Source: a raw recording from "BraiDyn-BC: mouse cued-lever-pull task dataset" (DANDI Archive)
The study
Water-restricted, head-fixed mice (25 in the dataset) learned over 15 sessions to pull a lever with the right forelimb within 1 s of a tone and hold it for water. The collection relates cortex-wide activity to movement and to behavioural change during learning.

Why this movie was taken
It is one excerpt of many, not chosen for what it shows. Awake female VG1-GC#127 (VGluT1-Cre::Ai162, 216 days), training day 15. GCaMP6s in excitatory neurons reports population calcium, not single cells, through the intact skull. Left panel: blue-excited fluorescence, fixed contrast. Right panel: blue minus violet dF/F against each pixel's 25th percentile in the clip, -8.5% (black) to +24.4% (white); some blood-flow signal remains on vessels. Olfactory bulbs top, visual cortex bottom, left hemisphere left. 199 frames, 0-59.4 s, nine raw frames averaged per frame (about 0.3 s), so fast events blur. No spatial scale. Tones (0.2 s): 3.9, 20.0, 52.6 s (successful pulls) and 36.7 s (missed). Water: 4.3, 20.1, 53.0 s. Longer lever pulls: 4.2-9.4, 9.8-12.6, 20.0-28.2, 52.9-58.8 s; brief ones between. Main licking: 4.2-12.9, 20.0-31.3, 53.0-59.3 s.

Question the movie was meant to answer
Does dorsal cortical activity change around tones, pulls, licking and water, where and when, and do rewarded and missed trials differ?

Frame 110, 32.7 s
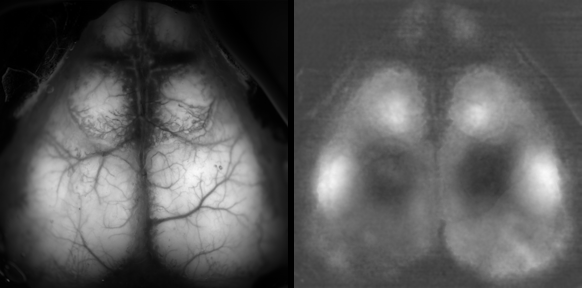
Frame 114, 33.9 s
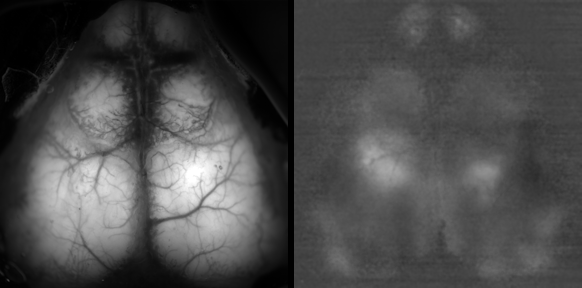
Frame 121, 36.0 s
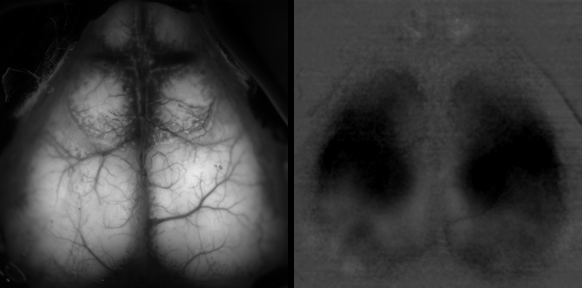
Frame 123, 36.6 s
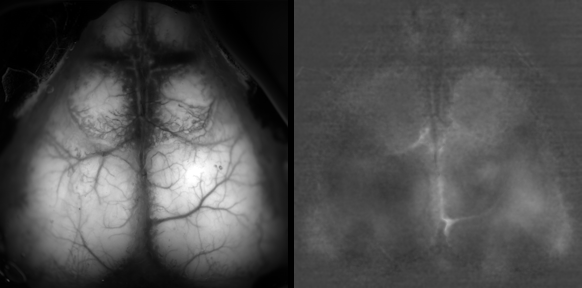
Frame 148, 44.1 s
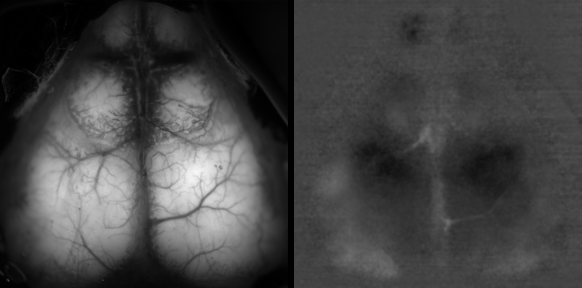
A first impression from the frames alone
Recurrent medial frontal-lateral somatosensory burst around a quiet or suppressed medial somatosensory core. Seen: the same mirror-symmetric four-patch pattern flares at 32.7-33.0 s, 46.8 s and 51.6 s. Medial somatosensory cortex stays near baseline at 32.7 s and well below it at 51.6 s. Weaker versions appear at 18.6, 19.5 and 39.0 s. From the notes: one burst comes with a brief pull and licking, two with neither, and body movement is low in all three. Inference: a whisking or facial-movement network with shared drive is the simplest reading. A brief abnormal discharge of the kind described in some GCaMP6 lines is an alternative. Visual cortex joining at 51.6 s and the repeated anatomical pattern do not settle which.

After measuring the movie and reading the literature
Brief paired bursts in whisker and frontal cortex
Three times in one minute, one trained mouse's whisker-touch area and a frontal area lit up together on both sides for roughly half a second or more; a face or whisker movement is the likeliest cause, but whisker movement and electrical activity could not be checked, so an abnormal brief discharge remains possible.

What could not be tested comes first: whether the whiskers or face moved, and whether there was an electrical discharge. Cause is therefore inferred.

What is seen: in this minute, three of three claimed bursts (32.7, 46.8, 51.6 s) light paired lateral and frontal patches. They are the three largest four-patch jumps (9-12 robust SD; next 4.1) and the three most focal (5.9-9.4; next 3.3). They appear in the blue panel alone, the skull is flat and the image does not shift. Averaging to 0.3 s blurs order and duration, so widths of 0.5-0.9 s are upper-end estimates, and the black floor and white ceiling clip extremes. Neither could make two paired foci. The excerpt is one minute, so rate and clustering are uncertain.

The lateral focus is very probably barrel cortex: whisker-pad stimulation in the same mouse peaks within about 10-20 pixels (two trials, one noisy). The frontal focus fits whisker motor cortex by relative position only. The medial core is spared, not reliably suppressed.

Recurrence is narrower than I first wrote. Against surrogate templates the map repeats specifically in one of four other awake movies, mouse #85; #51 is suggestive, #52 and the same mouse on day 3 are not specific, and the anaesthetised movie lacks the focal pattern despite a raw correlation of 0.78. In each of the three other mice, the most focal four-patch frame falls at about a tone (3 of 11 tones, p 0.026, post hoc), which favours a normal sensorimotor or twitch pattern; #127 shows none at 6 tones.

Links to recorded action are weak: one of three main bursts meets a pull or lick onset. Pooling two day-3 events gives 2-3 of 5, with p from 0.024 to 0.17 depending on frame timing and window. I no longer count this as firm support.

The rival is an interictal-like discharge, as in other GCaMP6 lines (PMC5604087). The main bursts stand apart within the clip, and no event of prominence >15 and width <1.2 s occurs in the other mice; lower thresholds remove that separation. Against it: 0.05 Hz rather than >0.1 Hz, barrel-centred focus, the match in #85, absence under anaesthesia, and the source paper's statement of no such activity (its figure not seen).

I give movement-related co-activation about 55% and discharge about 25%. Either is known in kind. What is left as new is a description of three events in one mouse, and a practical check: inspect #127 at 30 Hz with whisker tracking before treating its large transients as ordinary.

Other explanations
1. Interictal-like discharge: about 25%. For: >10% dF/F, brief, bilateral, frontal/somatosensory, 9-12 robust SD and far above the next jump in this clip; also 2 large brief events (of different, broader map) in this mouse on day 3; none at prominence >15 in the 3 other mice; weak link to recorded action. Against: 3/min (0.05 Hz) versus >0.1 Hz; lateral focus on barrel cortex; matching map in #85 at a tone/pull; none under anaesthesia; source authors report no such activity (figure not seen). Needed LFP and 30 Hz kinetics: not available.
2. Licking, pulling or reward command alone: about 7%. 1 of 3 fits.
3. Sound-triggered movement: about 5% for the main bursts (0 of 3 at a tone; unrecorded sounds possible), likelier in the other mice.
4. Another cortical state event without movement or discharge: about 5%.
5. Haemodynamic, motion or display artefact: about 3%.
6. Sniffing: bulb fell 6% at 46.8 s, not at 32.7 s; overall r -0.01.

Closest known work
Nearest opened: PMC5604087: large, brief, bilaterally symmetric events in somatosensory, motor and frontal cortex of GCaMP6 mice. Same: size, brevity, symmetry, region. Differs: LFP evidence, >0.1 Hz; Slc17a7-Cre;Ai95 0/7, Slc17a7-Cre;Ai93 1/5; Ai162 not found in the passages read. Left as new: only a description of 3 barrel-plus-frontal events in one Ai162 mouse.
PMC13326863 (opened, passages): brief spontaneous whisker/body twitches, also triggered by tones; differs: auditory cortex two-photon.
PMC10731520 (opened, passages): global widefield signal rises with whisking or forelimb movement; differs: social setting, no burst map.
PMC8285666 (opened, passages): whisker stimulus excites wS1, wS2, wM1, wM2, with reduced tongue/jaw cortex; differs: evoked.
PMC11136495 (opened, passages): twitch and whisk mapped to distributed neurons; differs: two-photon, preliminary.
PMC5196025 (opened, passages): wS1-wM1 pathway in whisking initiation; differs: electrophysiology.
PMC6086366 (Daigle 2018; could not be opened).

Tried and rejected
Rejected or came out against: map correlation as a repeat detector (anaesthetised 0.78 exceeds #52 and equals #51); repeat in 3 of 4 awake movies (1 of 4 is specific); action coincidence (p 0.024-0.17 pooled, about 0.4 to 0.7 main only); tone link in #127 (0 of 6); lick onset as sufficient cause; consistent medial suppression; bulb coupling; image shift and repeated frames; subtraction artefact. Brief-large class is threshold-dependent. Not testable here: whisker/face motion, LFP, 30 Hz kinetics, whole sessions.

